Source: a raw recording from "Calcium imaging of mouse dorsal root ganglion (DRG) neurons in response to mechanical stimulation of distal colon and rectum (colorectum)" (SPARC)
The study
Colorectum, spinal nerves and T12 to S1 ganglia are kept connected ex vivo in warm Krebs solution. The authors stimulate the colorectum mechanically (distension, mucosal shear) and chemically, to characterize the sensitivity of its sensory neurons and locate them among the ganglia.

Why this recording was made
It is one of many, taken ganglion by ganglion and stimulus by stimulus, and was not chosen for what it shows. It films the T12 ganglion of a female mouse (14.8 weeks, saline group). VGLUT2 sensory neurons express GCaMP6f, brighter when calcium rises. The stimulus, read from the file name, is probably graded distension (15 to 60 mmHg); onset times are not recorded. Only a small share of a ganglion's neurons serve the colon. Top: widefield fluorescence, reduced in size. Bottom: same field, aligned, each spot's rise over baseline relative to its surroundings (white 4%), lightly smoothed; whole-field changes are hidden, and movement, focus shifts or debris can light it up. 175 frames span 0 to 34.8 s, about 0.2 s apart; one in 12 was kept, so brief events can be missed. Scale not recorded.

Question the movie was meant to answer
Do any neurons in this ganglion change their calcium signal during the recording, and if so which and when?

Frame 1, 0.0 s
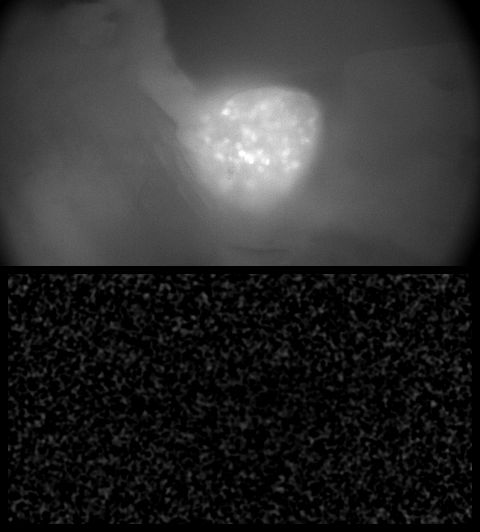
The T12 ganglion holds the cell bodies of sensory neurons whose peripheral axons run through the spinal nerve to skin, muscle and viscera, and whose central axons enter the spinal cord. A pale trunk joins one end of the ganglion, either spinal nerve or root. A few of these neurons probably end in the colorectal wall. There, stretch opens mechanically gated channels; if the ending reaches threshold, action potentials travel toward the cord and also invade the soma, where voltage-gated calcium channels let calcium in and GCaMP6f brightens. In other DRG work such transients rise quickly and decay over a second or more, so the soma reports its distant ending's firing. Graded distension, if that is the stimulus, would test which neurons fire and at what pressure.

At this moment the neurons appear to be at rest. Several dozen somata stand out, some tightly clustered, over a haze from deeper, out-of-focus cells, but steady brightness reflects GCaMP6f expression, resting calcium and depth together, so the brightest cells are not necessarily active. No soma rises above its baseline: the change map shows only fine noise, no stronger over the ganglion than outside it. Whether the colon is already distended cannot be told.

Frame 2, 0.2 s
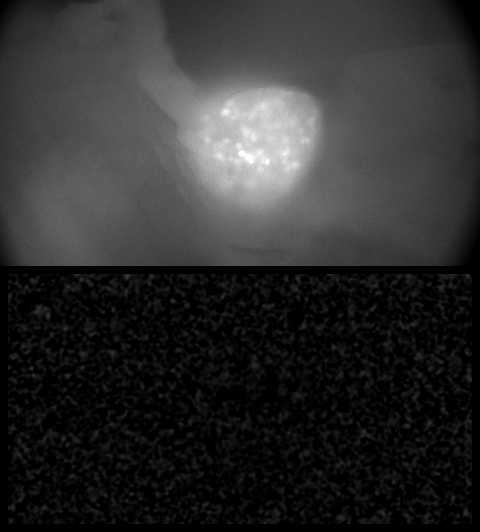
The ganglion's neurons stay at rest over this fifth of a second. No soma brightens against its surroundings, and the faint speckle in the change map is no stronger over the ganglion than over the tissue around it. That speckle is weaker than before only because the first frame has fewer neighbours to be smoothed with. The somata keep the same contrast, so neither a focus shift nor calcium entering many cells at once is needed to explain anything here.

In other neurons GCaMP6f begins to brighten within tens of milliseconds of a spike, so a strong burst in a well-focused soma would probably have begun to show. Single spikes, or firing in deep cells veiled by haze, could still go undetected. The quiet therefore argues against vigorous firing in the visible somata, but cannot say whether the colon is undistended, the stimulus is below threshold, or these neurons serve other tissues.

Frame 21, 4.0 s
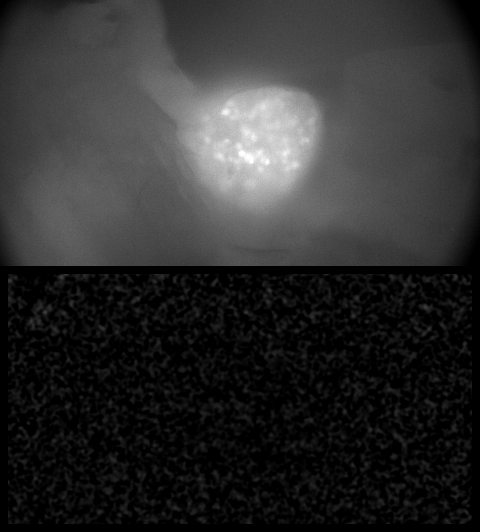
One T12 neuron has probably begun to admit calcium while its visible neighbours stay at rest. A dim soma on the trunk side of the ganglion, near a bright pair of cells, sits at baseline until about 2.5 s, then creeps up to nearly 1% above its surroundings by 3.2 to 4.0 s. That is too faint to catch the eye, but it is about twice the largest chance excursion found elsewhere in the ganglion. A slow start like this would fit a few spikes whose calcium adds up, though single spikes cannot be resolved.

The clustered bright cells keep the same brightness relative to their neighbours, which supports the reading that their glow reflects GCaMP6f level, resting calcium and depth, not ongoing firing. The only recurring patch in the change map lies in tissue beside the pale trunk, well away from the cell bodies, so slight movement or debris explains it better than neuronal calcium. Silence is also expected without a stimulus: most healthy sensory neurons fire little spontaneously, since their spikes normally start at the peripheral ending. Whether the colon is being stretched yet cannot be told.

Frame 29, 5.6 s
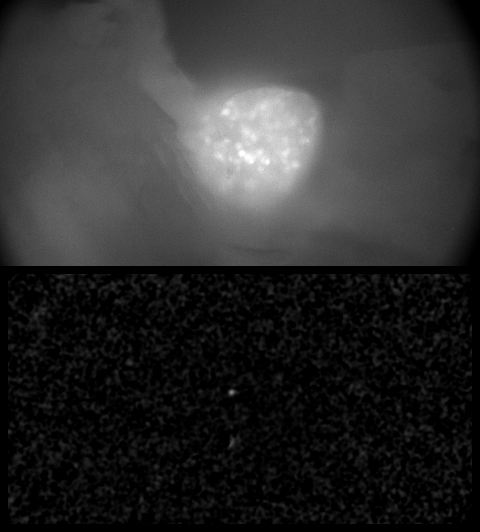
One neuron in the T12 ganglion is probably firing more and more. The compact, soma-sized spot on the trunk side, near a bright pair of cells, climbs to about 1.6% above its surroundings at 4.4 to 5.2 s and to nearly 3% by 5.6 s. The soma is hard to pick out in the raw fluorescence, so it is probably dim or partly veiled by haze. Its gradual build-up over about three seconds fits calcium from repeated spikes adding up faster than the cell clears it; in similar ganglia, summation begins above about one spike every two seconds (PMC6513768). The tissue hardly moves while the signal builds, and the edges of the brightest somata stay quiet, so movement is a poor explanation.

A second, fainter signal flashes at 5.4 to 5.6 s farther from the trunk, as a crescent beside a dark spot. In two other distension recordings of this ganglion the same crescent flashes at moments that mark the start or end of shifts lasting about five seconds, so it probably reports a mechanical jolt, perhaps the first pressure step, not a second neuron. If so, this neuron began to rise two to three seconds before that step, which favours spontaneous firing as the start of this episode.

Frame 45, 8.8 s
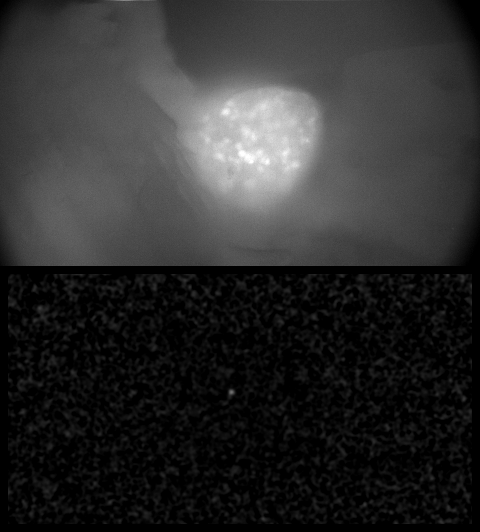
The neuron near the bright pair keeps its calcium raised throughout this interval. It stays close to its 5.6 s level, nearly 3%, until about 7.4 s, then settles to about 2.3% and is still clear at 8.8 s. A single brief burst would probably have faded further by now, since GCaMP6f in such somata usually returns to baseline within one to two seconds (PMC6513768). This soma was therefore probably still receiving spikes, with calcium extrusion and uptake into stores now slightly outpacing entry.

No other soma joins it. One responder among many silent neighbours is plausible for a ganglion with few colonic afferents, and in other work many distension-sensitive endings fire throughout a stretch while adapting. Without a recorded onset time, that link remains a guess.

The crescent beside the dark spot is gone by 6.2 s. A signal lasting about half a second is too brief for the usual clearance of somatic calcium, which supports a moment of tissue movement over a second active neuron.

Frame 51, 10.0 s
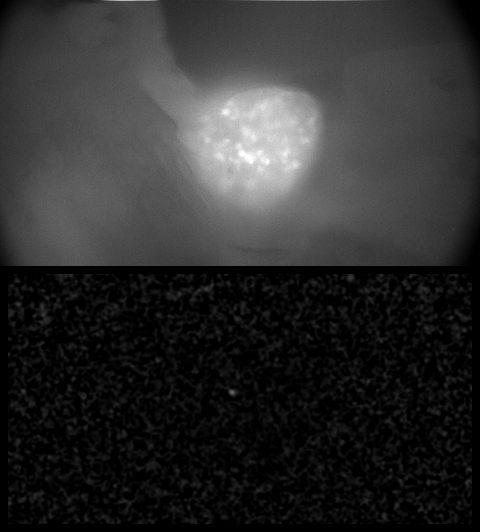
The same neuron is still the only one with raised calcium, and its decline has almost stalled. The soma near the bright pair stays compact and visible at every time point from 8.8 to 10.0 s. It flickers slightly and is perhaps a little weaker at the end, but any drop is no larger than the variation between neighbouring frames. More than five seconds after it emerged, this near-plateau is better explained by some continued, slower firing that roughly balances calcium extrusion and uptake than by a single burst clearing away. A slow calcium tail, from mitochondrial release for example, could look similar, and individual spikes cannot be resolved here.

The other visible somata stay quiet, so nothing suggests that more neurons are being recruited, as stepping to a higher pressure might do. A slowly adapting colonic afferent held under stretch would fit, but so would spontaneous activity.

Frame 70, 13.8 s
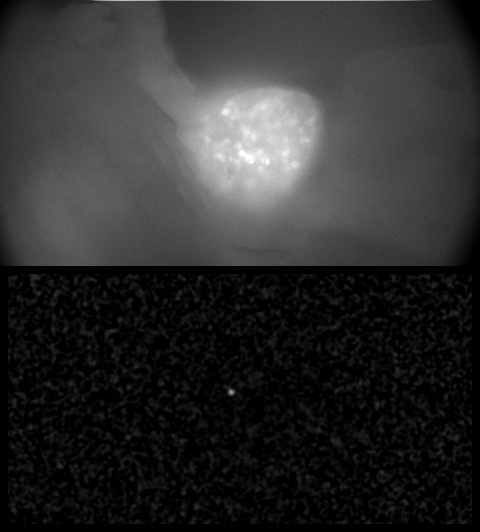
The same neuron lets most of its calcium clear and then begins a second, larger rise. From about 10.2 s its signal falls with a time constant near 1.4 s, but it levels off at about 0.8% from 11.2 to 12.0 s and does not quite reach baseline. It climbs again from about 12.4 s and stands above 3% by 13.8 s. The quick fall suggests that continued firing had been holding calcium up and then slowed sharply, while the residue may mean slow clearance or a few remaining spikes; the return probably marks renewed spiking. A focus change is a weaker explanation, because brighter somata nearby do not light up with it.

The crescent beside the dark spot flashes at 10.6 and 12.0 s, about five seconds after its first flash and then 1.4 s later. Distension steps of five seconds were used in the same kind of preparation (PMC6513768), so these jolts could mark the release of one step and the start of the next. The neuron's fall and second rise lie close to those moments, which would fit a stretch-driven ending, although its first rise began before any such mark. No other neuron joins.

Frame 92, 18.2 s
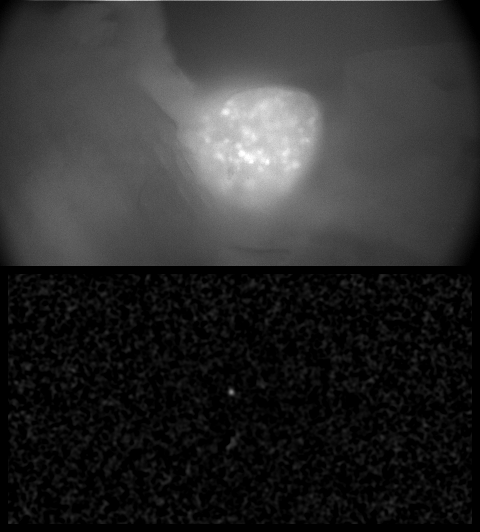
The same neuron sustains its second calcium episode at a higher level than the first, then begins to let it go. Its soma near the bright pair holds at about 3.6%, strongest from 14.6 to 16.6 s, and loses roughly a third of that by 18.2 s. The first episode showed that this cell clears most of its signal within one to two seconds, so a plateau of several seconds probably needs continued spiking to balance extrusion and uptake. The later decline then suggests slower firing, either from adaptation or because the drive has weakened.

The decline starts at about 16.6 s, close to a faint flash of the crescent at 17.2 s, some five seconds after the flash at 12.0 s. If these jolts bracket a second pressure step, this neuron fired through it, with the dip before it falling between two steps. Slow spontaneous bursting could produce the same two episodes by coincidence. No other soma joins, so nothing suggests wider recruitment. The crescent begins to return at 18.2 s, which again favours a brief tissue movement over a second active neuron.

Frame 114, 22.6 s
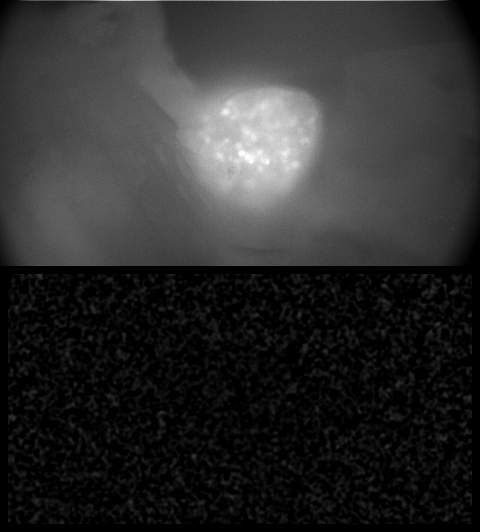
The active neuron ends its second episode and falls most of the way to baseline. Its soma near the bright pair holds at about 2.6% until 19.0 s, then drops with a time constant near 1.6 s and leaves a small residue of about 0.6% from 21 to 22.6 s. Firing had probably been slowing and largely stopped around 19 s, after which pumps and stores cleared the load about as fast as after the first episode. The residue may be slow clearance or a few remaining spikes.

The crescent peaks at 18.4 s as the whole ganglion shifts very slightly, then vanishes by 19.0 s. If this is the start of a third and stronger pressure step, the neuron went quiet during it, which is the opposite of what an ending that encodes rising pressure would do. Adaptation or a failing response to repeated stretch could explain that, but so could spontaneous activity unrelated to the colon. Each episode lasted about six seconds at half height; in the DRG of awake mice, spontaneous transients average 5.8 s (PMC6625980), though with a slower indicator. Two cycles are too few to call a rhythm. No other soma becomes active.

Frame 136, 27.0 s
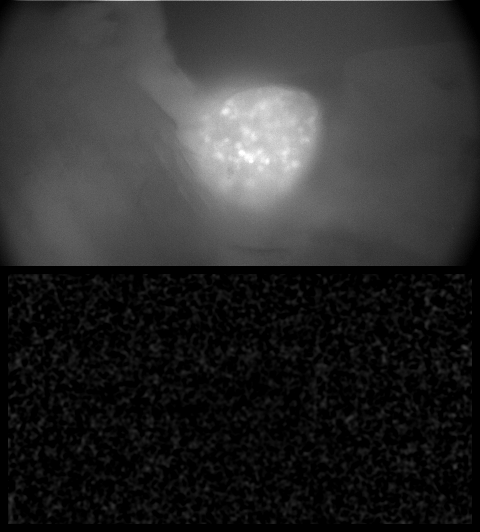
The active neuron finishes clearing its calcium and stays silent while the tissue around it is pulled. Its faint residue, still about half a percent at 23 s, is gone by about 24.4 s, so entry and clearance are back at their resting balance. Another episode of similar size would have been hard to miss, though a few isolated spikes could be. No other soma in the ganglion takes over.

At 25.0 s the ganglion, trunk and neighbouring tissue jump together by about a tenth of a soma's width and then creep slowly farther the same way. A smaller shift ended near 23.4 s. Two other distension recordings of this ganglion show this same pair of movements, smaller then larger, while two shear recordings do not, so this is probably the last and strongest pressure step. The neuron's silence under it argues against a simple stretch sensor that fires more as pressure rises. The ending may have adapted or stopped responding after earlier stretches, or its two episodes may have been spontaneous. Movement also cannot explain the earlier signals, since the spot stays dark when the tissue moves most.

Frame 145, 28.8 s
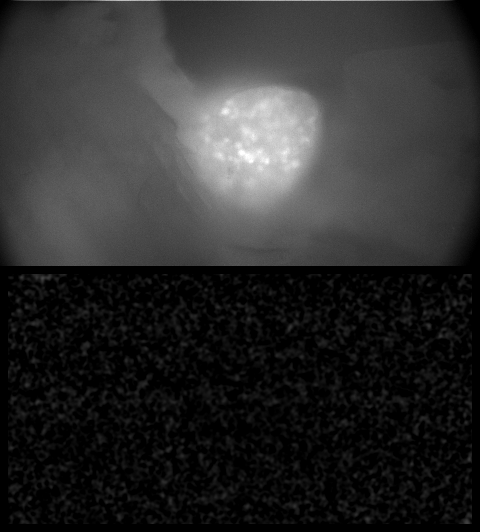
The ganglion stays quiet although it is still being held out of place. The neuron that fired twice remains at baseline from 27.0 to 28.8 s, and no other soma rises above its surroundings. The shared displacement of ganglion and trunk that began at 25.0 s persists and creeps a little farther, as tissue would under a maintained pull.

If the colon is being held at its highest pressure, none of the visible T12 somata reports it. That is plausible, because the distal colon's sensory neurons lie mainly in L6 and only a few in T10 to T12 (PMC11263295). In other work some thoracolumbar endings, such as those in the mesentery, adapt rapidly to distension (PMC6288476), so a brief response at the start of the step could also have been missed between the kept frames. For the neuron that fired twice, an adapted or unresponsive ending and the end of a spontaneous spell remain possible; a released stretch is unlikely while the displacement lasts. Deep cells could still have fired unseen.

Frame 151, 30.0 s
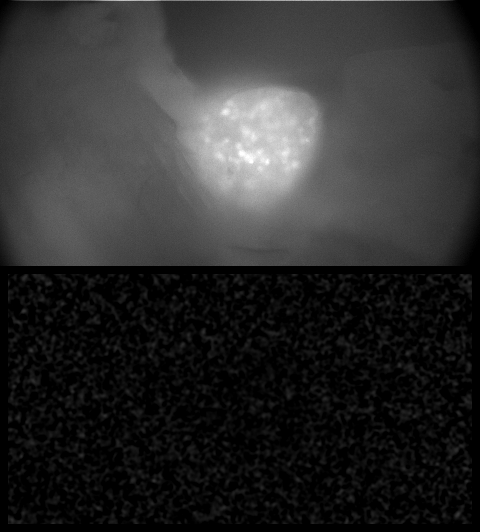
The tissue springs back while the ganglion's neurons remain at rest. The shared displacement of ganglion and trunk, in place since 25.0 s, holds until about 29.6 s and is largely undone by 30.0 s, close to five seconds after it began. That duration matches the five-second distension steps described for this kind of preparation (PMC6513768), so the colon's last stretch was probably released here.

The neuron that fired twice does not rise above the noise from 28.8 to 30.0 s, and no other soma brightens. It was therefore silent through the whole of this probable step, and release itself evokes no response by 30.0 s. Its calcium has been at baseline for about five and a half seconds. An adapted or unresponsive ending and irregular spontaneous firing both remain possible, and a few isolated spikes could still go unseen.

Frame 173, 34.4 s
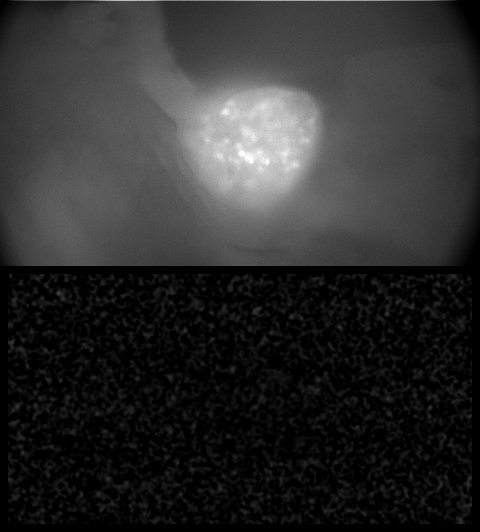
The neuron that fired earlier becomes active a third time, more weakly and briefly. The soma beside the bright pair starts to brighten at about 30.4 s, peaks near 1.6% at 31.8 to 32.2 s and is back at baseline by about 33.6 s. The rise is less than half as large as the second plateau and lasts about two seconds at half height, but it far exceeds the chance variation elsewhere in the ganglion and sits on exactly the same soma. A short run of spikes, cleared with a time constant near one second once it stopped, would produce this.

The cell was therefore still excitable after some six quiet seconds. Its firing resumed about half a second after the tissue sprang back, so it might follow the release of stretch, for example through a colonic contraction. Sporadic spontaneous firing fits as well, particularly as the cell stayed silent through the strongest probable step. No other soma becomes active. With the recording nearly over, one neuron has responded convincingly, from about 2.5 to 11 s, 12.4 to 21 s and 30.4 to 33.5 s, and its link to distension remains unproven.

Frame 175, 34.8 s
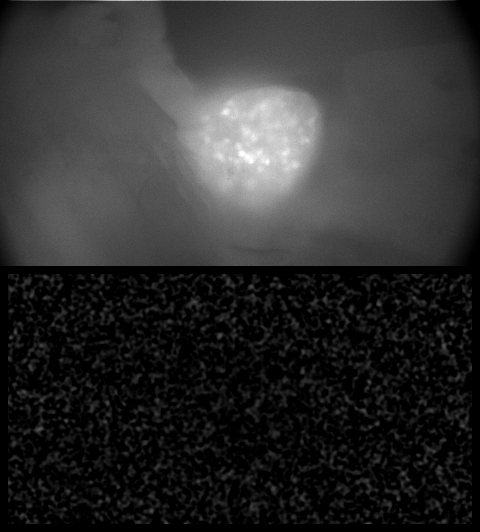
The ganglion ends the recording at rest, with no soma raising its calcium between 34.4 and 34.8 s. The neuron near the bright pair is back within the noise, so its third rise was brief and has not been followed by another. The speckle strengthens slightly in the last frame, but equally over the ganglion and the tissue outside it, as happens where the smoothing runs out of frames, so it is not neuronal calcium.

Over the whole recording, one T12 neuron changed its calcium convincingly, in two plateaus of about six seconds that probably reflect sustained spiking and one smaller rise of about two seconds. Its neighbours stayed silent, as expected if few of them serve the colon, although deep cells and isolated spikes could have been missed. Tissue jolts suggest four pressure steps of about five seconds, between about 5.5 and 30 s. The neuron was active during the first two, fell quiet in the third and silent in the fourth, and also fired outside them, so it did not encode pressure in a simple way. The pressure trace, or repeated distensions that evoke the same response, would be needed to decide whether stretch drove it at all.

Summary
The T12 ganglion houses sensory neurons whose peripheral endings fire when stimulated. When spikes invade the soma, calcium enters through voltage-gated channels and GCaMP6f brightens; pumps and stores then clear it. One dim soma near a bright pair, on the trunk side, was active three times. It began to rise at about 2.5 s, held nearly 3% from 5.6 to 7.4 s and a little less to 10 s, and fell to under 1% by 11.2 s. It rose again from about 12.4 s, peaked near 3.8% at 14.6 to 16.6 s, and had largely cleared by 21 s. A smaller rise, near 1.6%, ran from 30.4 to about 33.5 s. Calcium that cleared with a time constant of 1 to 1.6 s suggests that continued spiking sustained each plateau. No other soma responded convincingly. Small tissue jolts suggest four pressure steps of about five seconds (roughly 5.5 to 10.6, 12 to 17, 18.4 to 23.4 and 25 to 29.8 s). The neuron was active in the first two, declined in the third and was silent in the fourth, so simple pressure coding is unlikely; spontaneous firing remains possible.

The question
Yes: one neuron changed its calcium, from about 2.5 to 11 s, 12.4 to 21 s and 30.4 to 33.5 s. The compact spot at 5.6 s, at 15 s and near 32 s shows it, against its absence at 0, 28.8 and 34.8 s. Movement is an unlikely cause, because the spot was dark from 25 to 29.8 s, when the tissue was displaced most. The same soma also brightened by about 5% in a shear recording of this ganglion, which confirms a real, excitable cell. The crescent beside the dark spot is a movement sign, not a second neuron. Deep cells and brief events could have been missed. The cause is unknown, since stimulus times can only be inferred.

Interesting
1. The crescent flashed, and the tissue shifted, on a schedule of about five seconds on and 1.4 s off, with the largest shift last. Two other distension recordings of this ganglion show the same pattern and two shear recordings do not; five-second steps were used in similar work (PMC6513768). I am fairly confident that this reveals the distension steps. The saved pressure trace would test it.

2. The neuron dipped between the first two probable steps and rose in the second, yet it began two to three seconds before the first, was silent in the strongest, and fired again after release. Partial sensitivity with fading responses, contractions or spontaneous bursting could each give this. In another distension recording of the plane where its shear signal was strong, it did not respond, which favours spontaneous activity or an inconsistent response; confidence is moderate. Repeated distensions with unstimulated controls, then cutting the spinal nerve peripherally, would separate these.

3. The responder was dim while the brightest somata stayed silent. Resting brightness therefore did not predict activity here, although one cell proves little. High GCaMP6f could also buffer calcium and hide weak responses. Stimulating the spinal nerve electrically would show which somata can report spikes; retrograde tracing would show which serve the colon.

